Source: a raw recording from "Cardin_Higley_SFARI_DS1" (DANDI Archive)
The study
MeCP2 regulates gene expression; its loss causes Rett syndrome and its excess causes MECP2 duplication syndrome. The authors used widefield calcium imaging of the neocortex in awake, head-fixed mice to compare large-scale activity in control, MeCP2 knock-down and MeCP2 overexpression animals.

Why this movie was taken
It is one recording of many, from the control group (female mouse 22096, CRISPR MeCP2 control). The dorsal neocortex, both hemispheres, is seen from above. The indicator is GCaMP (470 nm excitation), which brightens with pooled neural activity; each pixel pools many cells, and the authors corrected for blood-flow effects. Left: fluorescence. Right: dF/F against each pixel's mean in this clip, from -3.0% (black) to +4.8% (white), so mid-grey is not exactly zero. No stimulus is listed, and no running or face-movement trace is given for this clip. The clip is an excerpt from a longer session, not chosen for its content: 0 to 59.7 s, 200 frames, about 0.3 s apart, each averaging 3 raw frames taken at 10 Hz. It is spatially subsampled, smoothed and enlarged, with no added motion or bleaching correction. Changes along the midline and rear veins are likely residual blood signal; mottling is noise. Scale is not recorded; the picture may be rotated or mirrored.

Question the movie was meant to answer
How, if at all, does calcium activity vary across the dorsal neocortex and over time in an awake control mouse?

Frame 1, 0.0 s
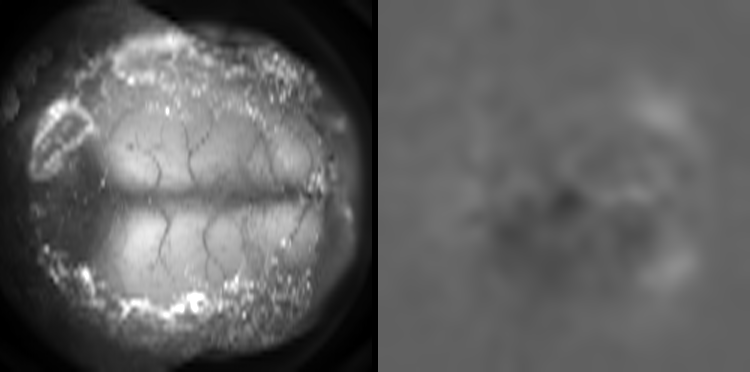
The dorsal neocortex of an awake mouse is close to its clip average here, with only weak regional differences in activity. The two hemispheres lie on either side of the dark midline, where the superior sagittal sinus runs, and surface vessels cross them as dark branches because haemoglobin absorbs light. When neurons fire, calcium enters and GCaMP brightens; each pixel pools somata, dendrites and axons from many cells, so the signal reports population activity rather than single spikes. In other awake mice, arousal, movement and sensory input drive this activity, and callosal and shared subcortical inputs often make it bilateral. This control animal shows what such spontaneous dynamics look like with MeCP2 at normal levels, the baseline for judging its loss or excess.

At this moment, one end of the cortex has a modestly raised patch near the lateral edge of each hemisphere. The pairing hints at coordinated activity in matching areas, although both patches lie near the window margin, and a single frame cannot establish it. Much of one hemisphere sits slightly below its mean, probably reflecting quieter populations. The dark spot and thin bright streak along the midline are more likely residual blood signal. Raw brightness mainly reflects indicator expression and optics, so it does not rank areas by activity.

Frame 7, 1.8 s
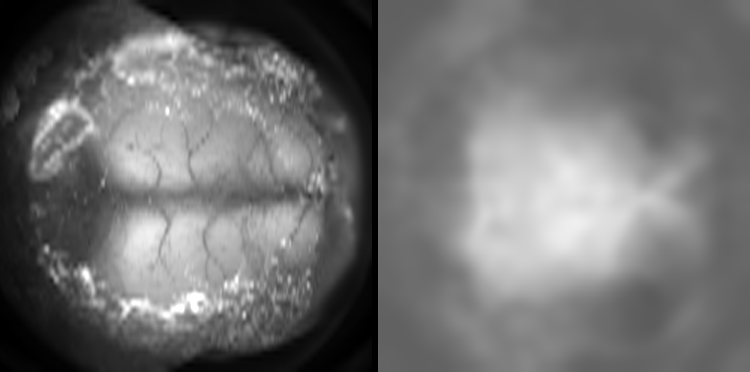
The cortex moves from quiet to broad, bilateral activation in two steps. Activity stays near or slightly below average until 0.6 s. By 0.9 s, medial populations on both sides of the midline brighten modestly and hold roughly level through 1.5 s. By 1.8 s, the signal jumps across most of both hemispheres to about 3-4% above the mean.

The lateral areas at the end where the midline signal forks, probably the rear (visual cortex), are largely spared, so a lamp change or uniform bleaching cannot explain the jump. Its rise within about 0.3 s fits synchronous neuronal calcium entry better than slower blood-volume change, although the fork itself may include venous signal.

In other awake mice, movement or arousal recruits wide cortical areas through thalamic and neuromodulatory input, reinforced by intracortical and callosal links. That is a likely cause here, but no behaviour trace can confirm it. The paired lateral patches seen at first had faded before this surge, so they were probably a separate, weaker event.

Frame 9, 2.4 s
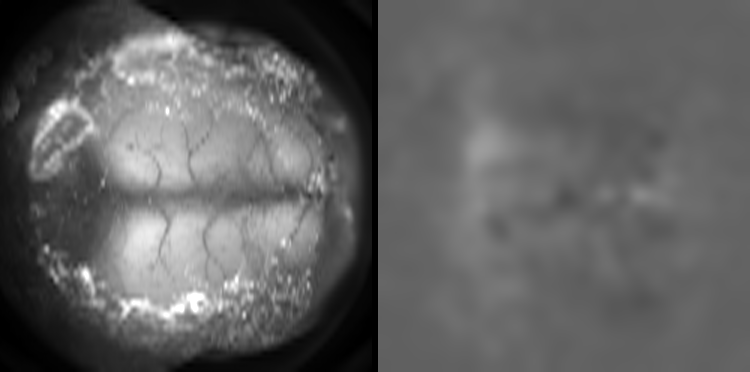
The cortex ends its surge almost as quickly as it began. By 2.1 s, activity across most of both hemispheres has fallen to about half its peak, and by 2.4 s it is close to the clip mean. The medial and central areas that were strongest at 1.8 s lose the most. The firing was therefore a brief synchronous burst: once spiking drops, neurons pump calcium out and GCaMP releases it, so the true firing probably stopped even earlier than the signal suggests. This brevity weakens sustained arousal or running as the cause and fits a short movement or a spontaneous cortical event better.

Recovery is uneven. A patch in one hemisphere, at the end opposite the midline fork (probably frontal, perhaps motor cortex), stays about 3% up at 2.1 s and remains raised at 2.4 s, with only a weak band along the matching edge of the other hemisphere. Frontal neurons may be firing longer there, although nearness to the window margin calls for caution. The remaining midline spots are probably blood signal.

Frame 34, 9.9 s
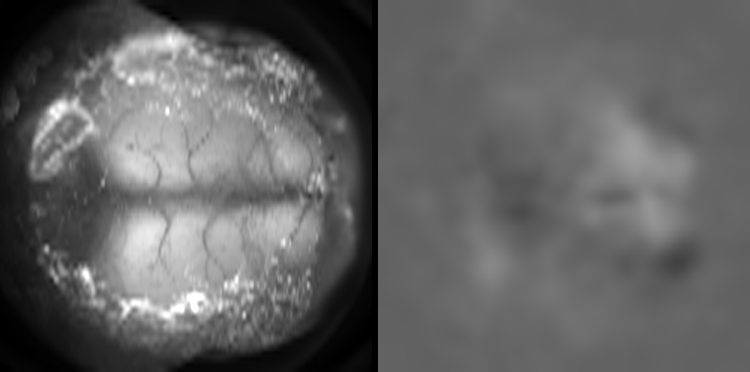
The cortex swings from its burst into a brief trough, then shifts to smaller regional fluctuations. Frontal and central populations are already 1-2% below their mean by 2.7 s, within 0.9 s of the peak. By 3.6 s the dip is deepest frontally in the hemisphere opposite the lingering patch, while rear lateral areas are spared. The trough is broadly deepest where the burst was strongest, so the recruited neurons probably fire less afterwards, through inhibition, adaptation or loss of shared drive. Dilated vessels absorbing more light could follow the same map and deepen the later part, although the onset is early for dilation. Most of it has lifted by 4.2 s, lasting longest frontally in the hemisphere that held the patch.

Rear populations then vary separately from the front. Rear lateral areas on both sides, probably visual, are about 1% down at 8.1-9.3 s while rear medial cortex stays near its mean. By 9.9 s rear medial, probably retrosplenial and medial visual, populations are 1-2% up, spreading further laterally in one hemisphere; in the other a small lateral area is still about 1% down. Activity is therefore not always global or symmetrical. The dark midline streak between them is probably blood signal.

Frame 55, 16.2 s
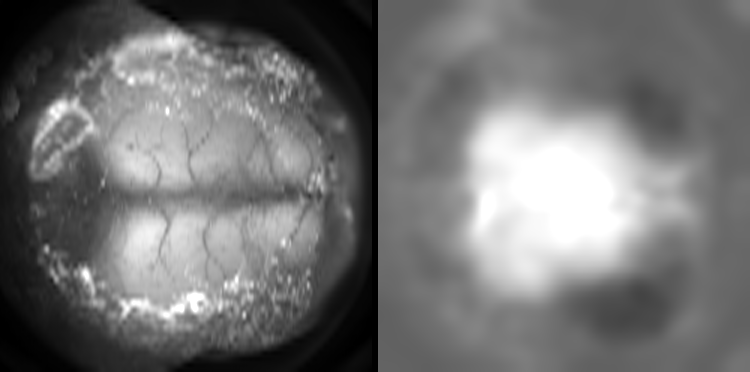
The cortex fires a second full burst, larger than the first, after two smaller activations. At 10.2 s central and rear medial populations rise together to about 2%, and rear medial cortex alone stays about 1% up at 11.1-11.4 s. At 12.3-12.6 s central and frontal medial populations reach about 2-2.5% on both sides, while a rear lateral area in one hemisphere is about 1% down. Most medial cortex then dips by 1-1.5% at 13.8 s and is slightly above its mean at 15.0 s. Central medial populations lead the burst, reaching 2.5-3% at 15.9 s when the front is at only 1-1.5%; by 16.2 s they exceed 4.8%, where the display saturates, and frontal areas are strongly raised. Vessels show no obvious shift, so tissue movement is an unlikely cause. Signal across the midline probably includes scattered light.

Rear lateral, probably visual, areas again stay out and fall to almost 1% below their mean, while the rear medial (retrosplenial) strip rises moderately. This repeated pattern suggests a shared network. In other mice running raises activity in limb sensorimotor and often visual cortex, so a brief body or limb movement seems likelier than running. The lateral dips may reflect inhibition or residual blood absorption.

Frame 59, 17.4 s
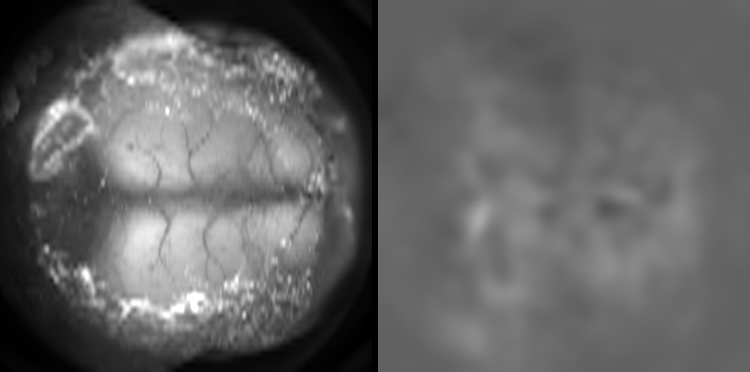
The burst shifts toward the front before it ends, so the cortical areas are active in sequence rather than as one block. Central medial populations lead at 16.2 s. By 16.5 s, frontal areas of both hemispheres also exceed the display limit, and they stay there at 16.8 s while rear medial populations are already falling. The signal then drops to about 2% up in a frontal-to-central band at 17.1 s and is near the mean by 17.4 s, as spiking falls and calcium is cleared.

The first burst also outlasted elsewhere in a frontal patch, but on one side; bilateral repetition makes a window-edge artefact less likely. Probably motor areas are recruited later or fire longer, through corticocortical or thalamic loops, although saturation hides the exact peak times.

The rear lateral dips fade as the burst ends. This close timing fits reduced firing or inhibition somewhat better than slow blood absorption, without excluding it.

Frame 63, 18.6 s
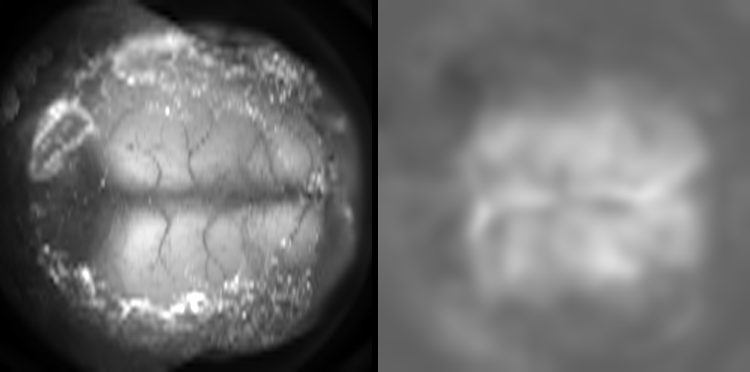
The front of the cortex falls silent in both hemispheres and then rejoins a third burst that starts at the rear. By 17.7 s frontal and central populations are about 1% or more below their mean, and by 18.0 s frontal areas are 2-3% down while rear populations, probably visual and retrosplenial, are already about 1% up. At 18.3 s the rear reaches 2-3% with the front still near its mean, and by 18.6 s almost the whole dorsal cortex is about 2-3% up.

The frontal trough mirrors the map of the burst just ended, deepest where that burst was strongest, so it probably reflects adaptation, inhibition or lost drive in the neurons that fired most. Vessel dilation could deepen it, and the dark and bright lines along the frontal midline are probably blood signal. The front then climbs over 4% in 0.6 s, too fast for blood alone. Rear neurons may recruit it through visual and retrosplenial links to motor cortex, or a shared thalamic or arousal input may reach the two ends at different times while the front is still recovering.

Rear lateral areas now take part, so their absence from the first two bursts was not a fixed rule. The cause may differ this time, perhaps broader arousal.

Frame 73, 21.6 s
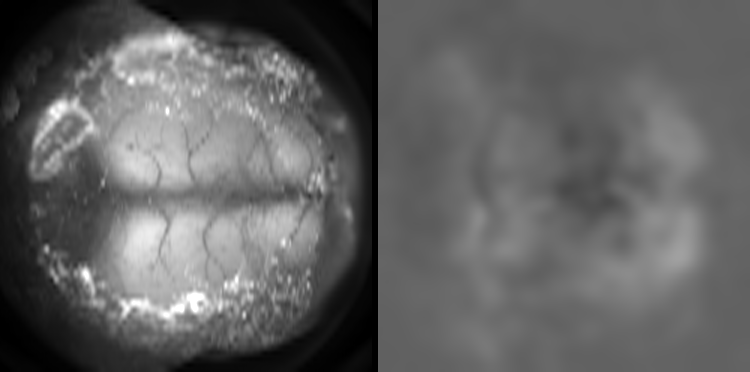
The third burst lasts longer than the first two and keeps the rear of the cortex active longest. At 18.9 s nearly all areas of both hemispheres peak together at about 3-4%, frontal populations highest, and rear lateral, probably visual, areas reach about 1.5-2.5%. The front, last to join, is first to fall: by 20.1-20.4 s it is within about 1% of its mean while rear populations hold at about 2-2.5%. Activity rises again across both ends at 20.7-21.0 s, so the cortex is probably driven a second time rather than simply clearing calcium.

The rear stays near or above 2% for about 3 s and visual areas are involved, so running or sustained arousal fits better here than for the earlier bursts; in other mice, running onset depolarises primary visual cortex (PMC5883328). No behaviour trace can confirm it.

By 21.6 s central medial populations, which led the second burst, have dropped to just below their mean while rear lateral areas remain about 1-2% up and the front about 0.5%. Central drive probably fell or inhibition rose, although delayed vessel dilation could deepen this dip, especially near the midline.

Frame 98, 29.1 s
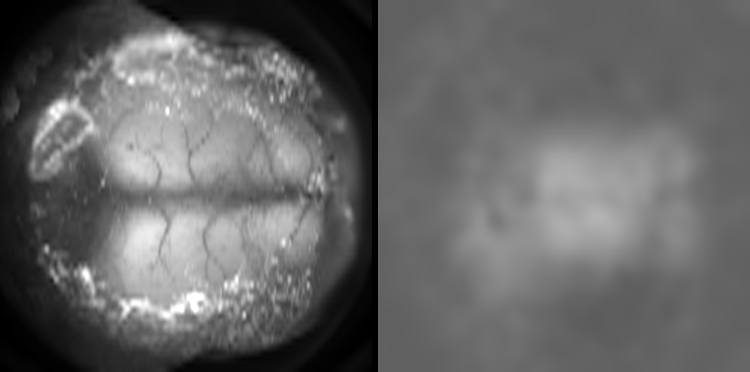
The cortex goes through its longest trough so far, then its medial populations reactivate from the rear. By 22.5 s the third burst is gone and central medial cortex is about 1.5% below its mean, deeper along the midline. This dip eases at 24.0 s, but by 25.2 s it has returned, and by 26.4 s it takes in rear medial cortex on both sides and the front of one hemisphere. Lateral areas stay near their mean.

The long third burst may have left adaptation, or drive to these areas may have fallen. Blood probably adds more here than in the faster changes: the darkest parts form branching lines along the midline, as expected if dilated vessels absorb light, while the broader dip could be either.

As the medial dip lifts, the rear lateral, probably visual, areas fall about 1.5% at 27.6 s and stay low. Paired rear medial patches, probably retrosplenial, lead the recovery at 28.2-28.5 s, and by 28.8 s central medial populations on both sides jump about 3% in 0.3 s to nearly 3% up, with the front at 1-2%. The step is too fast for blood alone and probably reflects renewed shared drive. By 29.1 s it is already fading, at about 2%. It resembles a weaker second burst, without visual areas.

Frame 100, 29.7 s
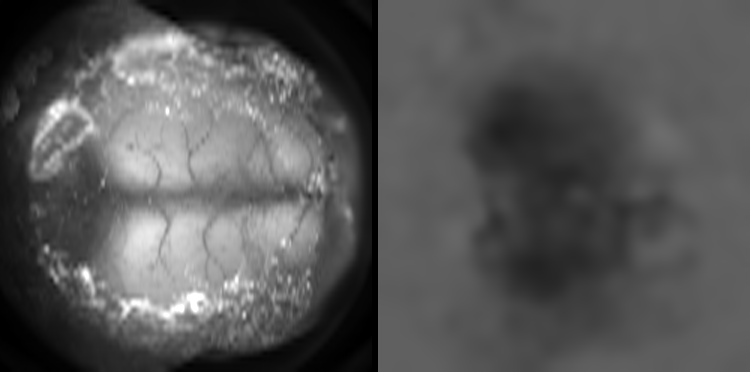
The central medial reactivation collapses instead of growing into another full burst, and much of frontal and central cortex falls quiet in both hemispheres. Medial populations drop from about 2% above their mean to near it by 29.4 s, then to nearly 2% below by 29.7 s. Frontolateral to central patches on both sides, probably motor and somatosensory cortex, dip first at 29.4 s and end lowest, at about 2% down. They started near their mean, so this does not show that the pause spread from them.

Calcium clearance after a brief event would return the signal toward its resting level; falling well below the mean suggests that ongoing firing also paused, probably through shared inhibition or withdrawn thalamic or neuromodulatory drive. The roughly 4% medial fall within 0.6 s is too fast for blood alone and extends beyond the vessels, unlike the slower preceding trough. Rear lateral, probably visual, populations stay near their mean, so the pause is regional.

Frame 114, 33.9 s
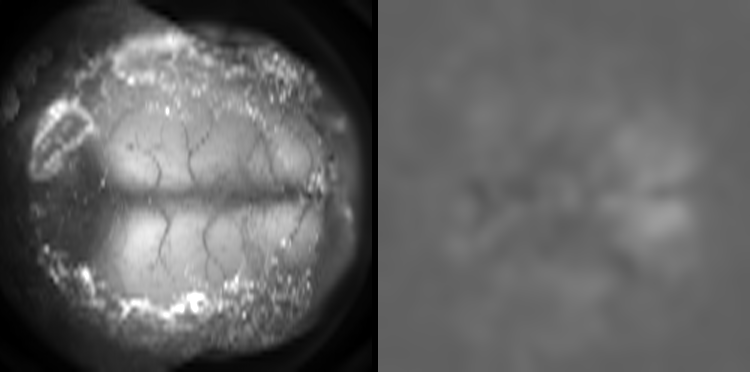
The pause deepens and then ends abruptly, from the rear forward, leaving the cortex in weak, mostly regional fluctuations. By 30.0-30.3 s, medial populations have joined the frontolateral ones, so frontal and central cortex in both hemispheres sits about 2% below its mean, while rear lateral, probably visual, areas stay near or slightly above theirs. At 30.9 s paired rear patches and lateral areas are already about 1% up while the front is still almost 1% down; by 31.2 s frontal medial cortex has reached about 1% too.

This recovery of nearly 3% within 0.9 s supports a brief halt in firing, since dilated vessels would probably refill the signal more slowly. Drive may return first to visual and retrosplenial areas, which the pause had spared, and then to the front through thalamic, neuromodulatory or corticocortical input, but it did not build into a burst.

After a shallow dip of about 1% at 32.7-33.0 s, rear medial populations, probably retrosplenial and medial visual cortex, rise to about 1-2% at 33.9 s, more strongly in one hemisphere. Frontal and central areas stay near their mean. As at 9.9 s, the rear can activate without the front; the dark midline streak there is probably blood signal.

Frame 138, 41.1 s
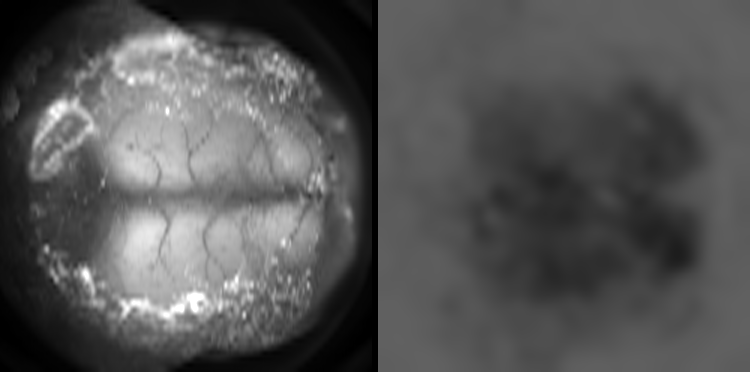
The cortex stays mostly quiet but is broken twice by brief bilateral activations. At 34.5 s frontal, central and rear medial populations on both sides jump from near their mean to about 2-3% within 0.3 s, with rear lateral areas largely spared, and by 35.4 s the signal has fallen to about 1-1.5% below its mean. By 36.3 s the dip is deepest frontally on both sides, nearly 2% down, and it largely lifts by 37.5 s, when rear lateral, probably visual, populations rise to about 1.5% in the stronger hemisphere.

Medial cortex is about 1% down at 39.0 s, and by 39.9 s rear lateral areas on both sides are 1-1.5% down. They stay down while frontal and central populations activate at 40.5 s, to about 1.5-2%. By 41.1 s most of both hemispheres is 1-1.5% below its mean.

Both activations resemble weaker bursts: abrupt, shared by the hemispheres, poor in visual signal and followed by a dip. Brief movements or spontaneous thalamic or neuromodulatory drive could trigger them. The falls of 3% or more within 0.6-0.9 s are too fast for blood alone, so firing probably pauses afterwards through inhibition, adaptation or lost drive; vessels may contribute to the slower frontal dip.

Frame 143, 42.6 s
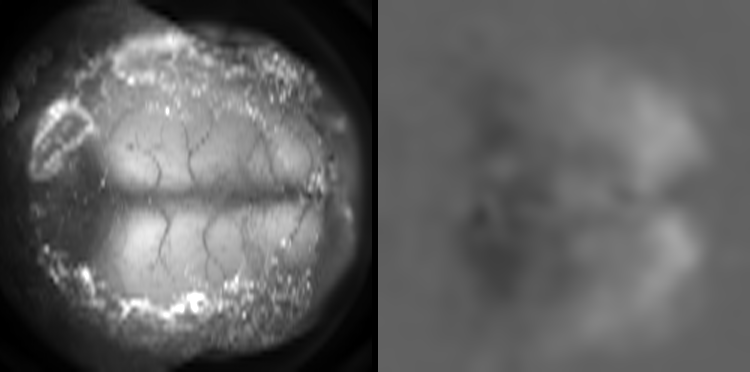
The cortex-wide quiet deepens briefly, breaks in one step, and then gives way to bilateral rear activation. By 41.4 s, frontal and central populations on both sides are about 2% below their mean, but by 41.7 s most of the cortex is within about 1% of it. That recovery, about 1% in 0.3 s across both hemispheres at once, is fast for blood alone, so reduced firing probably made up much of this dip.

Frontal populations lag, staying about 1% down on both sides, while rear populations, probably visual and neighbouring retrosplenial cortex, begin to rise at 42.3 s and reach 1-2% up in both hemispheres by 42.6 s. The rear therefore leads the recovery, as it led the third burst near 18.3 s. It had also been low since 39.9 s, before the front quietened, so visual areas may follow a partly separate cycle. Renewed visual thalamic drive, rebound from inhibition or rising arousal could each explain their early return; callosal links or shared input would keep the two sides together.

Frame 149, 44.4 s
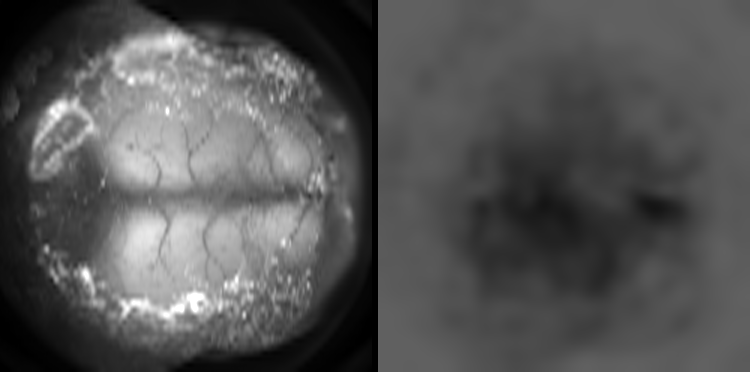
The cortex passes activity from rear to front and then falls quiet in both hemispheres. Rear lateral, probably visual, populations peak at about 2-2.5% up at 42.9 s, then activity shrinks to paired rear medial patches, probably retrosplenial and medial visual cortex, by 43.5 s. At 43.8 s frontal areas on both sides reach about 1-2% while the rear lateral edges have already dipped below their mean.

Central cortex between them brightens only weakly, so this looks less like a smooth wave than a relay, perhaps through known long-range links from retrosplenial and visual areas to frontal motor cortex. Separate inputs arriving in turn would look similar. The rear-first order repeats that of the third burst at 18.3-18.9 s, although the change is weaker and central cortex hardly joins.

By 44.1 s most areas have dropped below their mean, with frontal cortex in one hemisphere lagging, and by 44.4 s central medial populations are about 2% down. The fall, 2-3% within 0.6 s in places, is too fast for blood alone and probably overshoots simple calcium clearance, so firing probably paused through inhibition or lost shared drive. The darkest rear midline streak is probably blood signal.

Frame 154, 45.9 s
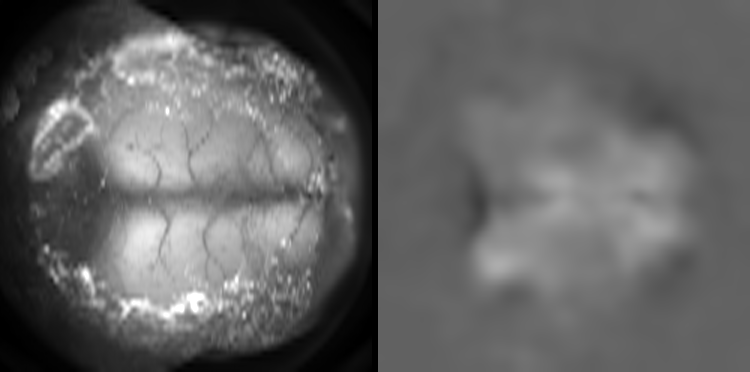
The cortex climbs out of its pause from the rear forward, then activates across most of both hemispheres in one step. Rear populations, probably visual and retrosplenial, pass just above their mean by 45.0 s, first and more strongly in one hemisphere. A frontal patch, probably motor cortex, follows on one side at 45.3 s, while central cortex is still over 1% down. By 45.9 s central medial populations on both sides have risen by about 2-3% in 0.6 s to about 1.5% up, close to the rear and frontal patches.

This centre-last order repeats the rear-to-front relay near 43 s, but now central cortex joins fully. Rear activity may help recruit it through long-range links, or a rising arousal or thalamic drive may reach each area at a different time. The final step is too fast for blood alone. Rear lateral edges stay out or dip slightly below their mean, as at 16.2 s and 40.5 s, so that pattern returns. The dark frontal midline spot is probably blood signal.

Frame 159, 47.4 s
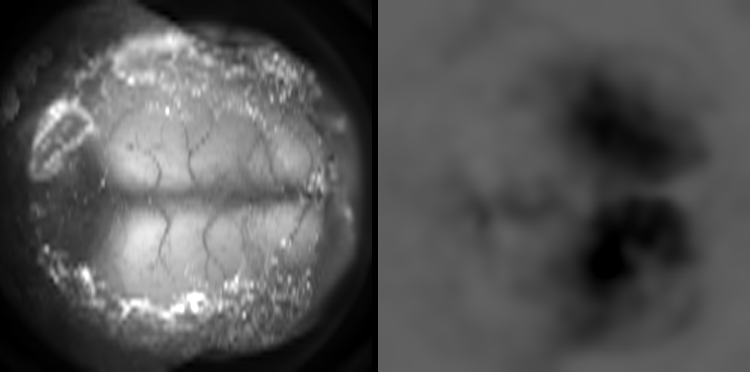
The cortex finishes its widespread activation, and the rear of both hemispheres then falls into its deepest pause so far. Central medial and rear populations reach about 2-3% up at 46.2 s. By 46.5 s frontal medial populations peak near 3% on both sides while central lateral cortex is already fading, so the front again peaks late.

By 46.8 s the signal is roughly halved across most of the cortex. At 47.1 s paired lateral patches between central and rear cortex are about 1.5-2% down; the dip then spreads rearward, and by 47.4 s it reaches the display floor of -3% in one hemisphere. Frontal areas only settle near their mean.

Parts of the rear swing over 4% in about 0.6 s, too fast for blood alone and below simple calcium clearance. Visual and neighbouring parietal neurons probably stopped firing together, through inhibition or withdrawn thalamic drive. It is the opposite of the pause at 18.0 s, when the front fell silent and the rear was active, so either end can shut down alone. A less affected rear lateral patch in the deeper hemisphere suggests that neighbouring areas differ.

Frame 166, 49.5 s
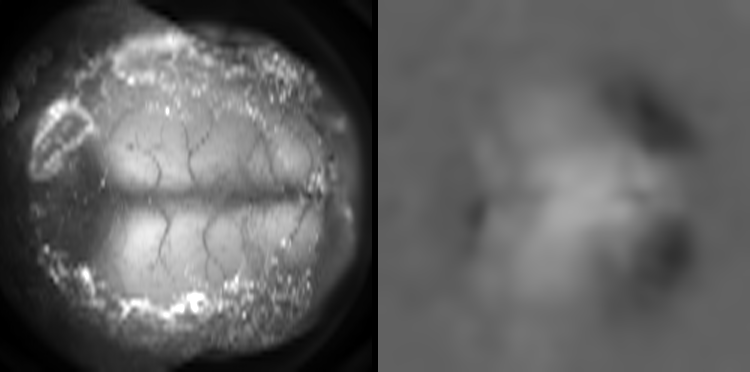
The pause spreads from the rear of the cortex to the front, then gives way to a new central activation. By 47.7 s rear populations on both sides reach the display floor, and at 48.0-48.3 s rear medial cortex is about 3.4% down. By 48.0 s the quiet has entered central medial cortex, and by 48.6 s it reaches frontal areas, about 2% down, while rear lateral, probably visual, populations are recovering. At 48.9 s frontal and central medial areas are still about 2% down and rear medial cortex similar.

This forward spread suggests that reduced excitation passes through corticocortical links or that thalamic drive withdraws in sequence. Recovery does not repeat the order: visual areas lift briefly, but rear medial cortex, the deepest, is last to return, still 1% down at 49.2 s when central cortex is back at its mean. Vessel dilation could deepen and prolong the medial part.

Central cortex climbs about 4% within 0.6 s, too fast for blood alone, to about 2% up at 49.5 s. Rear lateral patches on both sides dip again to about 1.5% down, repeating their exclusion from the first two bursts and favouring active inhibition or opposing drive there.

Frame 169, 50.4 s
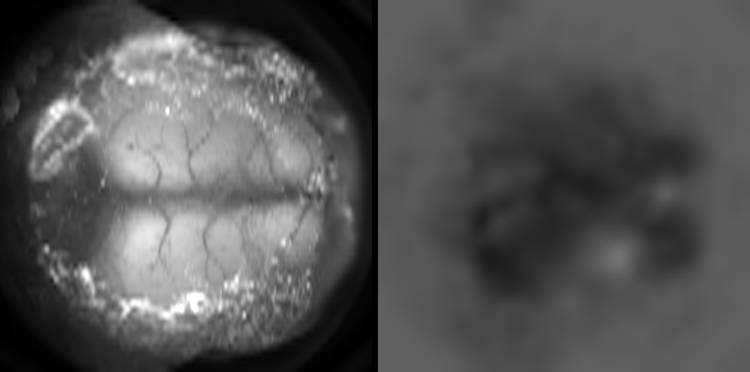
The central activation collapses within a second, and most of both hemispheres falls quiet together. Central medial populations drop from about 2% above their mean to under 1% by 49.8 s, then to nearly 2% below by 50.4 s. A fall of about 4% in 0.9 s is too fast for blood alone and overshoots calcium clearance, so ongoing firing probably paused too, through inhibition or lost shared drive. Frontal medial areas lag, near their mean at 50.1 s while central cortex is already slightly below, as the front did in earlier bursts.

Rear lateral, probably visual, populations stay low throughout and do not rebound as the centre shuts down. This weakens the idea of a simple push-pull between them; they may have a separate, longer withdrawal of drive.

One patch between central and rear cortex, perhaps parietal, rises to about 0.5% above its mean by 50.4 s in one hemisphere only. It probably receives local input that callosal coupling does not share, though a single frame cannot show whether it lasts.

